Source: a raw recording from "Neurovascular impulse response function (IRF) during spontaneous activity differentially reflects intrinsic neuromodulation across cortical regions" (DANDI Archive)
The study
The authors use widefield imaging of dorsal cortex in awake, head-fixed mice to ask whether the coupling between spontaneous neuronal activity and blood changes depends on neuromodulators.

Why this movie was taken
It is one of many resting-state recordings, not chosen for its content, so it may be uneventful. No stimulus is given. The female Thy1-jRGECO1a mouse has EEG electrodes and windows over both hemispheres, anterior up (possibly rotated or mirrored). Left: population neuronal calcium (jRGECO1a). Middle: norepinephrine (GRAB-NE). Right: total haemoglobin, i.e. blood volume from reflected light. Each panel shows the same field as change from each pixel's clip median; brighter is more. Single cells are not resolved. The clip covers 0-54 s in 181 frames, 0.3 s apart; in the middle and right panels every other frame is interpolated. Fluorescence was corrected for haemoglobin absorption, but vessel artefacts can remain; motion and bleaching were not corrected. Black is outside the exposed cortex. Scale not recorded. Separately recorded pupil diameter was 35-44% of eye diameter until about 30 s, then 45-57%; whisking and body movement were highest around 36-40 s.

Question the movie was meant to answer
How do calcium, norepinephrine and blood volume vary over time and across cortex, and how do they relate to each other and to arousal?

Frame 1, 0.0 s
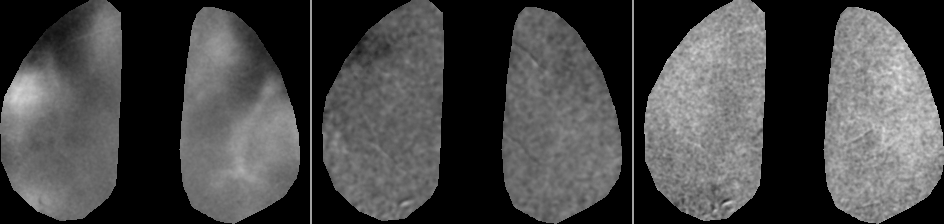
The dorsal cortex of an awake mouse is running on its own activity here, with three linked players. Thy1-jRGECO1a reports calcium summed over many excitatory, largely pyramidal neurons, including their dendrites and axons in the upper layers. GRAB-NE reports extracellular norepinephrine, released by widely branching axons of the locus coeruleus, a brainstem nucleus that fires more with arousal. Total haemoglobin reports blood volume, set mainly by dilation and constriction of arterioles. In other work, local activity dilates vessels about a second later, while norepinephrine can constrict them and also alters neuronal and astrocyte state. The recording asks whether that coupling changes with arousal.

At the start the pupil is fairly small, so arousal is probably moderate to low. Neuronal calcium is already patterned by region: it is low in anterolateral cortex of both hemispheres, yet high in a lateral patch just behind this in one hemisphere and moderately raised in lateral-posterior cortex of the other, so the hemispheres are only partly matched. Norepinephrine is nearly even and close to its typical level for the clip, slightly low only in anterolateral cortex of one hemisphere, arguing against a strong release event now. Blood volume is mildly raised and broad, somewhat more laterally in one hemisphere, and does not copy the calcium map, perhaps because it still reflects earlier activity. Thin lines follow surface vessels and may be residual artefact.

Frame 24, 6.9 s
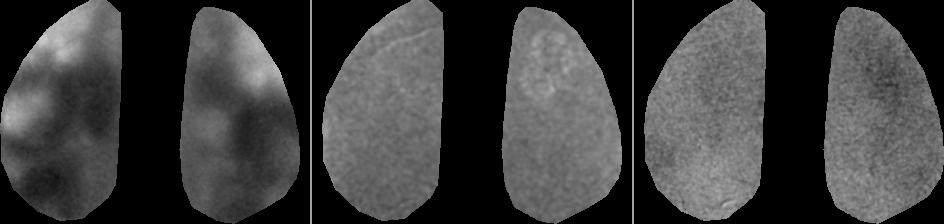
Cortical neurons keep rearranging their activity about every second, the large, slow, regionally synchronised fluctuation typical of quiet, low-arousal cortex. Neuronal calcium collapses first at 0.3-0.6 s across anterior and anterolateral cortex of both hemispheres, then intense lateral bursts flare on both sides at 0.9 s and are gone within one frame. A second steep anterior pause follows at 3.6 s. These are probably shared pauses in firing, coordinated through callosal or thalamic connections. By 4.5 s medial cortex has recovered, and by 6.9 s the pattern is reversed: anterolateral cortex is active on both sides while much of medial and posterior cortex is low, with an extra lateral patch in one hemisphere.

Blood volume becomes lateral-weighted on both sides from about 1.5 to 2.4 s, strongest around the spot that burst at 0.9 s in one hemisphere, as expected of arteriole dilation about a second after local activity. It then dips at 3.0 s, fills broadly to 5.4 s, and falls by 6.9 s, most clearly in lateral and anterolateral cortex of one hemisphere where calcium is now high anteriorly.

Norepinephrine changes slowly and nearly everywhere, falling to a trough at 3.0 s and ending modestly raised, so the fast calcium swings are not matched by comparable local release.

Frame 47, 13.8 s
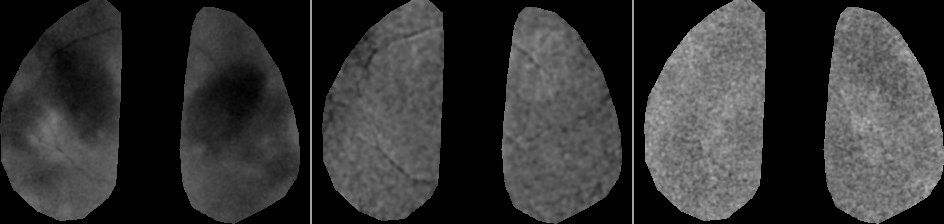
Cortical neurons continue their slow synchronised fluctuations, now strongly matched across the hemispheres, while the first sizeable norepinephrine rise passes over the cortex. Calcium shifts from anterolateral to medial and posterior cortex by 9.3 s, then at 10.2 s intense lateral patches appear in near-mirror positions, probably in sensory cortex and linked through callosal or shared thalamic input. They are gone by 11.4 s. At 13.5 s medial cortex surges on both sides, and within one frame, by 13.8 s, that territory and the cortex around it fall quiet.

GRAB-NE is at a trough at 10.2 s, climbs through 12.6 s and peaks at 13.2 s about 1.6% above its typical level, strongest anteriorly and laterally, then is back to its usual level by 13.8 s. The locus coeruleus is the likely source: whisking and body movement rise a little at 10-12 s, although the pupil does not widen.

Blood volume rises broadly by 8.1 s, including the anterolateral cortex that was active at 6.9 s, which suggests vessel dilation after a delay. The 10.2 s bursts leave no clear focal rise, because by 12.6-13.2 s blood volume has fallen about 1 uM almost everywhere, refilling as GRAB-NE drops. Noradrenergic constriction fits, but the sensor falls within 0.6 s in mirror image to the blood, so leftover haemoglobin absorption may contribute.

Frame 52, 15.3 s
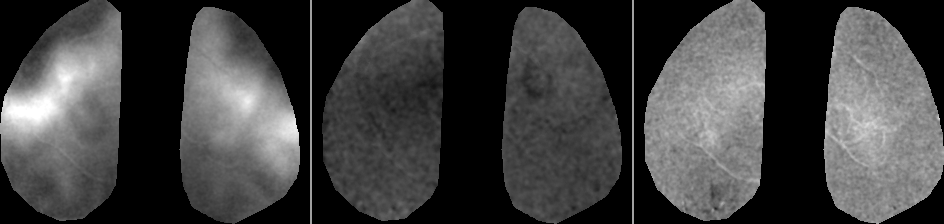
Local neurovascular coupling shows clearly here, followed by a deep, shared neuronal pause and a strong rebound that resembles the down-to-up transition of slow waves. Pial vessels, probably arteries, dilate in medial cortex from 14.1 s, and a branching vessel stands out most at about 14.4-14.7 s in one hemisphere, with a weaker, roughly matching rise in the other; blood volume also rises in surrounding tissue. This medial filling peaks about 0.9 s after the medial calcium surge of 13.5 s, in the same territory on both sides, as expected if that burst of firing dilated the local arterioles. The branch then fades while a longer posterior vessel becomes clearer.

Neuronal calcium reorganises moderately until 14.7 s, collapses at 15.0 s in anterior and anterolateral cortex of both hemispheres, then surges within one frame along a band from lateral to anteromedial cortex on both sides. The most anterior-lateral edge stays quiet, so recovery is regional.

GRAB-NE falls through 15.0 s, most in medial patches near the rising blood volume. Less norepinephrine could relax vessels, but residual haemoglobin absorption could produce the same local dip.

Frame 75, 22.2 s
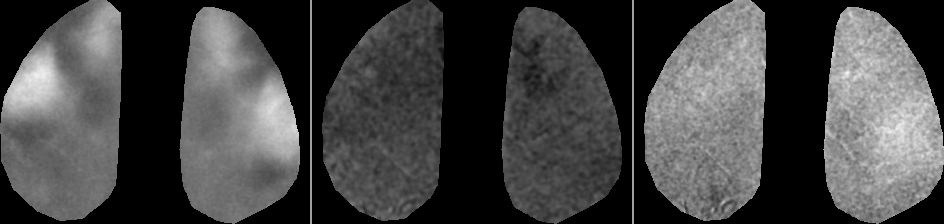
Cortical neurons stay in the quiet-state regime, and the 15.3 s surge breaks into patches rather than spreading. By 15.9 s intense anterolateral patches burn in near-mirror positions, and they recur until about 18.0 s, while central cortex falls. Lateral cortex is active on both sides at 16.5 s and again at 18.6 s. After a widespread pause at 18.9 s it fires broadly and strongly on both sides at 19.2 s, pauses at 19.8 s, much more deeply in one hemisphere, and returns by 20.7 and 22.2 s. This is probably a sensory network repeatedly turning on and off.

The dilated medial vessels lose their excess blood by 16.5 s, and medial blood volume stays low until 19.8 s in one hemisphere. Around the anterolateral patches blood volume rises relative to the rest of cortex from 16.2 s on both sides, higher and longer in one, which fits delayed dilation after repeated local firing. Blood volume then recovers broadly from 20.4 s, strongest laterally in one hemisphere by 21.6 s.

GRAB-NE stays within a modest range, low at 18.0 s, near its usual level from 19.2 to 21.6 s, and low again at 22.2 s. It is low together with blood volume at 16.8 s, so the two do not simply oppose each other here. The small, still steady pupil argues against a large arousal shift.

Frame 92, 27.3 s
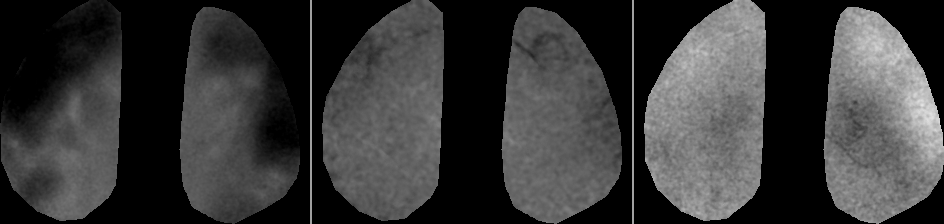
Cortical neurons keep alternating between shared active and silent phases, and blood volume follows the lateral ones closely. The lateral calcium patches shift posteriorly on both sides by 23.1 s, then give way at 24.0 s to a lateral pause. Recovery is staggered: one hemisphere builds a strong lateral patch from 25.5 s that lasts to 26.7 s, with a weaker anterior one, while its partner regains only modest activity until an intense anterolateral and lateral burst at 26.7 s. By 27.3 s anterior and lateral cortex are silenced on both sides, probably a shared down-state.

In the hemisphere that was active longer, blood volume rises at the lateral edge by about 25.8 s and extends anteriorly by 27.3 s, while medial cortex stays low. This resembles the calcium map about a second earlier, consistent with delayed arteriole dilation. Its partner's briefer burst brings only a small anterolateral rise by 27.0 s, so duration of firing probably matters as well as peak activity.

GRAB-NE is low at 23.1 and 26.4 s but higher at 24.0 and 27.3 s. With the pupil still small, these brief, broad swings are not clear evidence of arousal, and residual haemoglobin absorption may contribute.

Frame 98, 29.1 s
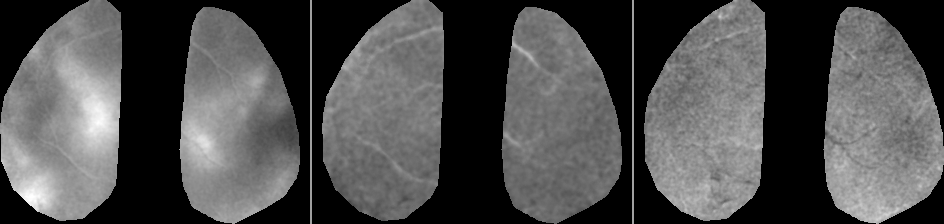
Cortical neurons leave the shared silent phase in steps, ending in a strong activation that may mark the start of an arousal shift. Calcium partly recovers at 27.6 s, then small anterior patches flash in near-mirror positions at 27.9 s, probably paired motor or sensory areas, while lateral cortex stays low. By 28.8 s calcium surges within about one frame in medial cortex of both hemispheres, more strongly in one, with a posterolateral patch there; at 29.1 s it extends anterolaterally. Whisking and body movement rise slightly at 28-30 s, so the surge may be partly movement-related.

Blood volume evens out by 28.2 s as medial cortex refills, then falls, including laterally. This fits a delayed response to the lateral silence; no clear medial rise follows the surge yet, as expected if dilation takes about a second.

GRAB-NE dips near 28.2 s and is modestly higher at 29.1 s, as the pupil starts to widen, so norepinephrine release may be beginning. However, vessel lines sharpen in all three signals, so brain movement or residual absorption could contribute.

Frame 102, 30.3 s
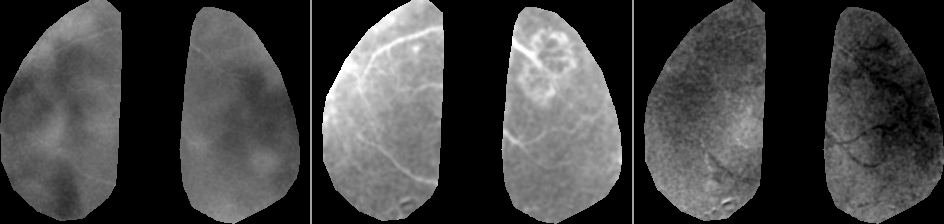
The locus coeruleus is probably releasing norepinephrine across cortex now, the clearest sign yet of an arousal shift. GRAB-NE climbs steadily from 29.4 s on both sides, most in anterior and lateral cortex, beyond its earlier brief swings, as the pupil begins to widen. Ring-like anterior patches in one hemisphere may mark uneven sensor expression or vessel artefact rather than local release.

Pial vessels, probably arteries, lose blood in the same period: branching vessels darken progressively by 30.0-30.3 s and blood volume falls anteriorly and laterally, more deeply in one hemisphere. This fits norepinephrine-driven constriction, though falling haemoglobin absorption could inflate the sensor signal, and interpolation blurs which came first. Medial cortex of the other hemisphere instead fills from 29.4 s, plausibly a delayed response to its strong calcium surge.

That surge has collapsed by 29.4 s. Paired anterior patches return briefly at 29.7 s beside quiet lateral cortex, then neuronal activity becomes weaker and more fragmented, perhaps as arousal begins to desynchronise it.

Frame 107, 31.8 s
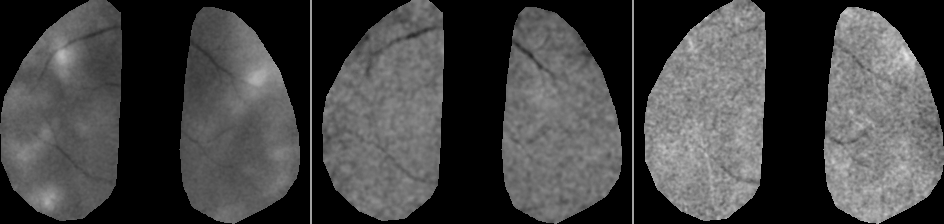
The norepinephrine pulse proves brief: GRAB-NE peaks near 30.6 s anterolaterally and 31.2 s over most of cortex, falls steeply by 31.8 s, and is still dropping although the pupil is widening. This suggests a short locus coeruleus burst rather than sustained release. The ring-like patches fade with it.

Blood volume broadly does the reverse, but not in step. Cortex empties most deeply at 30.6 s, especially laterally in one hemisphere, and tissue is already refilling on both sides at 31.2 s, when the sensor is at its highest over most of cortex; branching surface vessels lag. Constriction followed by relaxation would fit only if the sensor trails the norepinephrine acting on vessels. The emptier hemisphere shows no stronger norepinephrine rise, so its quiet lateral neurons, or vessels that simply swing more, probably contribute. Vessel lines turning from high to low in the sensor keep haemoglobin contamination possible.

Neuronal calcium forms focal patches, lateral on both sides at 30.9 s, posterolateral at 31.5 s and anterolateral in near-mirror positions at 31.8 s. My suggestion of desynchronisation now looks premature. Anterolateral refilling begins by 31.2 s, so the 31.8 s patch cannot have caused it.

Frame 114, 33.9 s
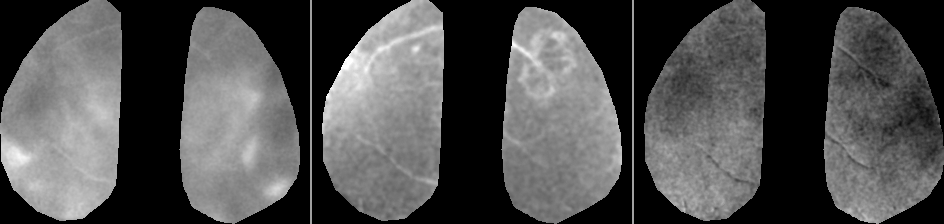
The locus coeruleus probably fires again, releasing a second norepinephrine pulse as the pupil widens and whisking and body movement pick up at 32-34 s. GRAB-NE first sinks to a low at 32.4 s, then climbs on both sides from 33.0 s, most strongly in anterolateral cortex of one hemisphere. The burst near 31 s therefore looks like one of a series. The ring-like anterior patches are dark at the low and bright at 33.9 s, which favours a fixed feature, such as uneven sensor expression or vessels, over local release.

Blood volume mirrors this: it is high until 32.4 s, then drains from lateral and anterolateral cortex, while posteromedial cortex is relatively spared. Near-mirror anterolateral calcium patches flare at 33.0 s, yet that cortex is still losing blood 0.9 s later, so constriction probably outweighs local dilation. Residual haemoglobin absorption could exaggerate the opposition.

Neuronal calcium still alternates: a broad rise at 32.1 s, a patchy pause at 33.3 s and posterolateral patches at 33.9 s. Slow synchrony thus persists despite rising arousal.

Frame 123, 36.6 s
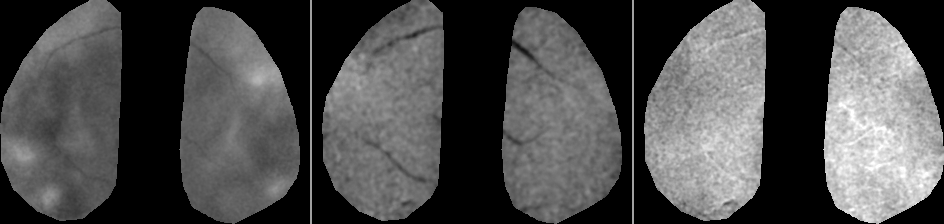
Cortical arterioles are switching from constriction to broad dilation as the second norepinephrine pulse ends. GRAB-NE stays raised from 34.2 through 36.0 s, strongest anterolaterally in one hemisphere, then loses about 70% of its rise within 0.6 s, so this release is longer than the first. Meanwhile blood volume remains low laterally apart from a partial refill at 34.8 s, and a branching surface vessel, probably an artery, empties at 35.4 s. Within about 0.6 s after 36.0 s both hemispheres refill, one about twice as strongly, with adjoining medial branches filling conspicuously.

Neurons pause at 34.8 s, then lateral cortex on both sides bursts intensely at 35.4 s and is quiet again by 35.7 s, leaving smaller patches at 36.6 s. The refill follows that burst by roughly the expected second, but it is broad and medially strong, so local activity cannot explain it alone. Loss of norepinephrine and the onset of whisking or movement around 36 s are plausible contributors. The sensor's fall coincides with the refill and its vessel lines turn dark, so residual haemoglobin absorption probably exaggerates its speed.

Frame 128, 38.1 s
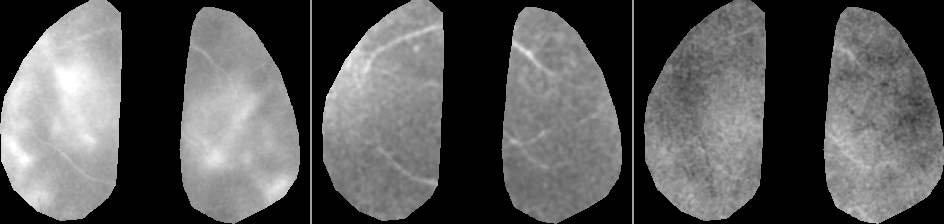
Cortical neurons switch from scattered patches to a broad, building activation during the period of strongest whisking and body movement. Neuronal calcium rises in medial cortex from 37.5 s, much more widely in one hemisphere, and by 38.1 s it also covers lateral and posterior cortex there. The partner activates mainly posteromedially and posterolaterally. Unlike the 35.4 s burst, this rise grows over at least 0.6 s, so movement-related sensory and motor drive probably contributes, although slow spontaneous synchrony could still take part.

The locus coeruleus is probably releasing a third pulse. GRAB-NE is low at 37.2 s, then climbs on both sides, again most anterolaterally in one hemisphere. Blood volume, high until about 37.2 s, drains by 38.1 s, deepest in anterolateral cortex, while more medial and posterior tissue is relatively spared. Noradrenergic constriction, partly offset by dilation over active medial cortex, would fit, but vessel lines brightening in the sensor and calcium signals keep movement and residual absorption possible.

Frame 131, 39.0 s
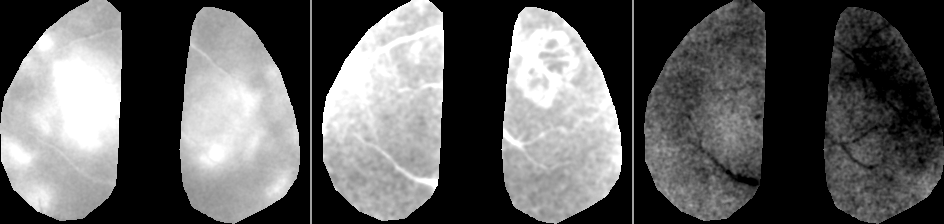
The locus coeruleus is probably driving the strongest norepinephrine release so far, during peak whisking and movement. GRAB-NE climbs through every frame to 39.0 s across both hemispheres, by about as much in each, and is strongest anteriorly; the ring-like patches brighten in their usual place in one.

Blood volume drains over the same 0.9 s, first in anterolateral tissue. Surface vessels follow: medial branches in one hemisphere, probably arterial, still hold excess blood at 38.4 s but are emptied by 39.0 s, as is a long posterior vessel of uncertain type in the partner. Noradrenergic constriction fits. One hemisphere loses about twice as much blood as the other for a similar sensor rise, so residual absorption alone is unlikely to explain the sensor signal, though movement could add to it.

Neuronal activation builds unevenly: calcium slackens by about a third at 38.4 s while staying well above its resting level, then surges medially by 39.0 s, much more in one hemisphere. Medial tissue there keeps relatively more blood, perhaps because dilation following the 38.1 s activity partly offsets constriction.

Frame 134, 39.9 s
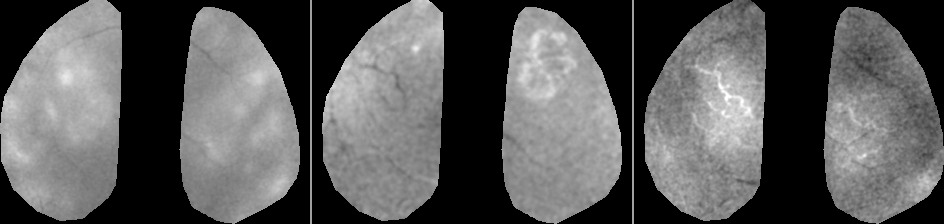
Local neurovascular coupling now stands out as norepinephrine subsides. Pial arterioles in medial cortex fill from about 39.3 s, and by 39.9 s a branching tree is strongly dilated over the hemisphere that had the larger calcium surge. Weaker branches fill in its partner, including near its posteromedial active patch. This follows the 39.0 s surge by under a second, though the 38.1 s activity may also contribute. The surge itself persists at 39.3 s, then decays to small patches on a background that is still raised.

GRAB-NE falls throughout but is still about half its peak at 39.9 s, so arterioles dilate medially while norepinephrine probably remains elevated. Local drive therefore seems able to overcome it, and easing constriction probably aids the broader, slower refilling. Dark sensor lines now trace the dilated branches, showing that haemoglobin absorption does leak in along vessels.

The long posterior vessel is probably a vein: it widens toward the midline and only drifts back toward baseline while the finer branches dilate. In other awake mice, large draining veins lose haemoglobin early when movement starts (PMC11931294).

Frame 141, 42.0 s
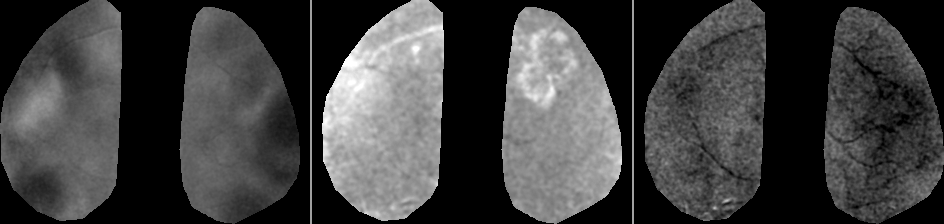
The locus coeruleus is probably firing again, ending a brief vascular refill with a fourth norepinephrine pulse. GRAB-NE keeps declining to 40.8 s, never quite reaching its usual level, while blood fills both hemispheres, most at 40.2 s over the medial arteriole tree already dilated. By 41.4 s GRAB-NE has jumped, again most anterolaterally in one hemisphere and in its partner's ring-like patches, and it remains high at 42.0 s. This pulse comes after the movement peak, but whisking and movement are still somewhat raised at 40-42 s and the pupil is wide, so it may belong to the same bout.

Blood volume drains laterally first; the medial tree still holds some excess blood at 41.4 s but has lost it by 42.0 s, when branches in the partner are strikingly emptied. Constriction fits, and blood loss is again deeper in the partner of the hemisphere with the stronger sensor rise, though bright sensor vessel lines indicate leakage.

Neurons grow quieter by 40.8 s, then lateral cortex bursts in one hemisphere at 41.1 s and in both at 41.4 s. The later hemisphere holds its burst at 41.7 s, then collapses within a frame, so slow alternation survives arousal.

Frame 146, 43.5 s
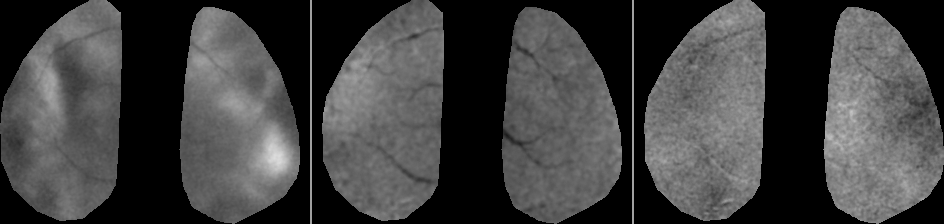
The fourth norepinephrine pulse is ending, and cortical vessels are probably relaxing as its constricting influence fades. GRAB-NE falls steadily from 42.0 s on both sides, last in anterolateral cortex of one hemisphere, where blood volume also recovers slowly. Both hemispheres start refilling by 42.3 s, most in medial and posterior tissue, and the emptied branches regain blood. In the partner, lateral cortex stays blood-poor at 43.5 s; its neurons were silent at 42.0-42.3 s, so weak local drive probably adds to lingering constriction.

Dark vessel lines appear in the sensor by 42.6 s, when those vessels hold little or no visible excess blood. Dilation alone therefore cannot explain these lines; oxygenation changes or small brain movements may contribute.

Neurons stay broadly quiet until 42.6 s, then recover out of step. One lateral patch flares at 43.2 s and is gone by 43.5 s, when a more posterior lateral patch ignites in the other hemisphere. Interhemispheric coupling thus looks looser here, and the general refilling precedes both bursts.

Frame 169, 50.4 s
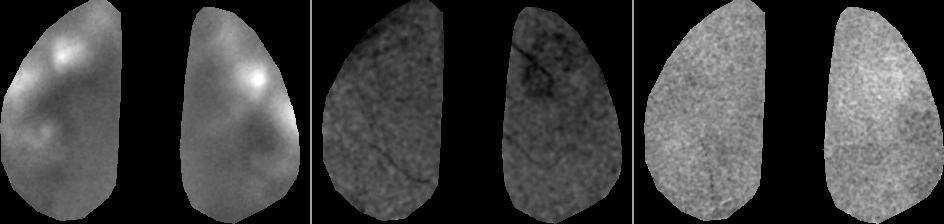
The locus coeruleus has probably fallen quiet, removing constricting drive. GRAB-NE stays near its usual level with only a small rise at 46.2-46.8 s and no fifth pulse, then sinks by 48.6 s to its lowest since the pupil widened, about the depth of the troughs seen with a small pupil, and remains low at 50.4 s. The fall is deepest anteriorly, including the ring-like patches, where earlier rises were large. It is too abrupt for bleaching alone, yet the pupil is still wide, so pupil size does not track this decline closely.

Blood volume shows local influence plainly. At 45.0-45.3 s lateral cortex bursts intensely on both sides while anterolateral cortex stays quiet, and in one hemisphere this is echoed at 45.9-46.8 s by high lateral-posterior and low anterolateral blood volume. Broad filling peaks at 47.4 s, before renewed lateral activation at 47.7-48.0 s. Low norepinephrine afterwards brings only a modest anterior and medial refill, so relief from constriction is not followed by large dilation. Embossed vessel edges at 49.2 s suggest some movement.

Neuronal synchrony persists: lateral cortex falls silent at 48.6 s on both sides, for longer in one, and near-mirror anterolateral patches ignite at 49.5 s and keep recurring to 50.4 s.

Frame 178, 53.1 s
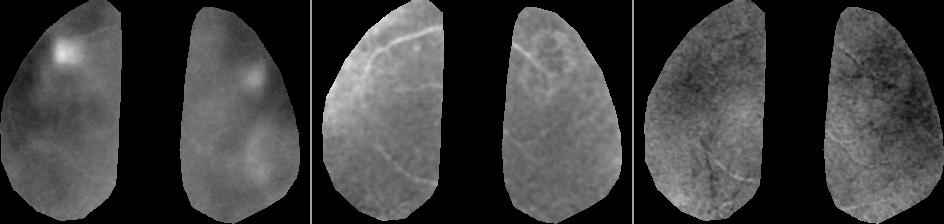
The locus coeruleus probably fires again, so the silence I inferred at 50.4 s was only a pause. GRAB-NE returns to near its usual level by 51.0 s and stays there to 52.8 s, apart from an early anterolateral rise, then climbs steeply by 53.1 s on both sides, most in the same anterolateral cortex as earlier pulses. Whisking and body movement are raised at 50-52 s, a little ahead of it.

Cortical vessels again end up moving oppositely. Blood volume holds steady to 51.0 s, then builds broadly to about 52.2 s, with medial branches filling conspicuously in one hemisphere. It then drains within about a second, deepest laterally in that hemisphere, while its medial branches retain some blood. Most of the excess is already gone at 52.8 s, before the sensor has risen across most of cortex, so norepinephrine measured here does not clearly lead the blood loss. An anterior vessel also switches from dark to bright in the sensor as it loses blood, so haemoglobin leakage contributes there.

Neuronal calcium's anterolateral patches vanish by 51.0 s, and activity shifts posterolaterally, mainly in one hemisphere. Anterolateral patches then reignite, first in one hemisphere at 52.8 s and in both by 53.1 s. Blood falls around them nonetheless; any local dilation may still be delayed or outweighed by constriction.

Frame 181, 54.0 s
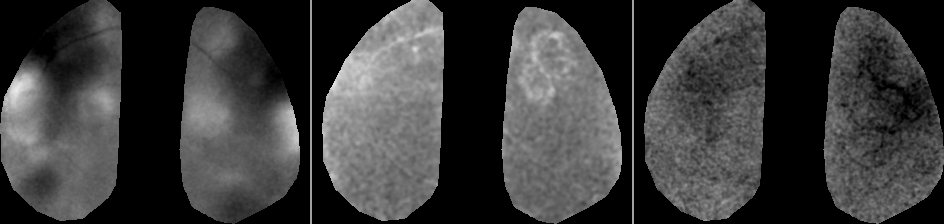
The fifth norepinephrine pulse has probably peaked and is starting to clear, while pial arterioles are still constricting. GRAB-NE is highest at 53.4 s, again most anterolaterally in one hemisphere, then fades by 54.0 s; its partner's ring-like patches stay bright. Blood volume drains broadly by 53.4 s. Anterolateral and lateral tissue then regains a little blood on both sides, while lateral branching vessels in one hemisphere, probably arteries, become strikingly empty by 53.7-54.0 s. Surface vessels thus lag the tissue, as they did after the first pulse. The anterolateral cortex active at 53.1 s remains blood-poor 0.9 s later, so constriction probably outweighs local dilation.

Neurons still alternate rapidly. An intense lateral burst in one hemisphere at 53.4 s, with a weaker posterolateral partner, collapses by 53.7 s. By 54.0 s lateral and medial patches ignite on both sides, probably a linked sensory network, while much of anterolateral cortex falls silent. That silence spreads far beyond the dark vessel line, so artefact alone cannot explain it. The clip ends before any delayed dilation to this activity could be seen.

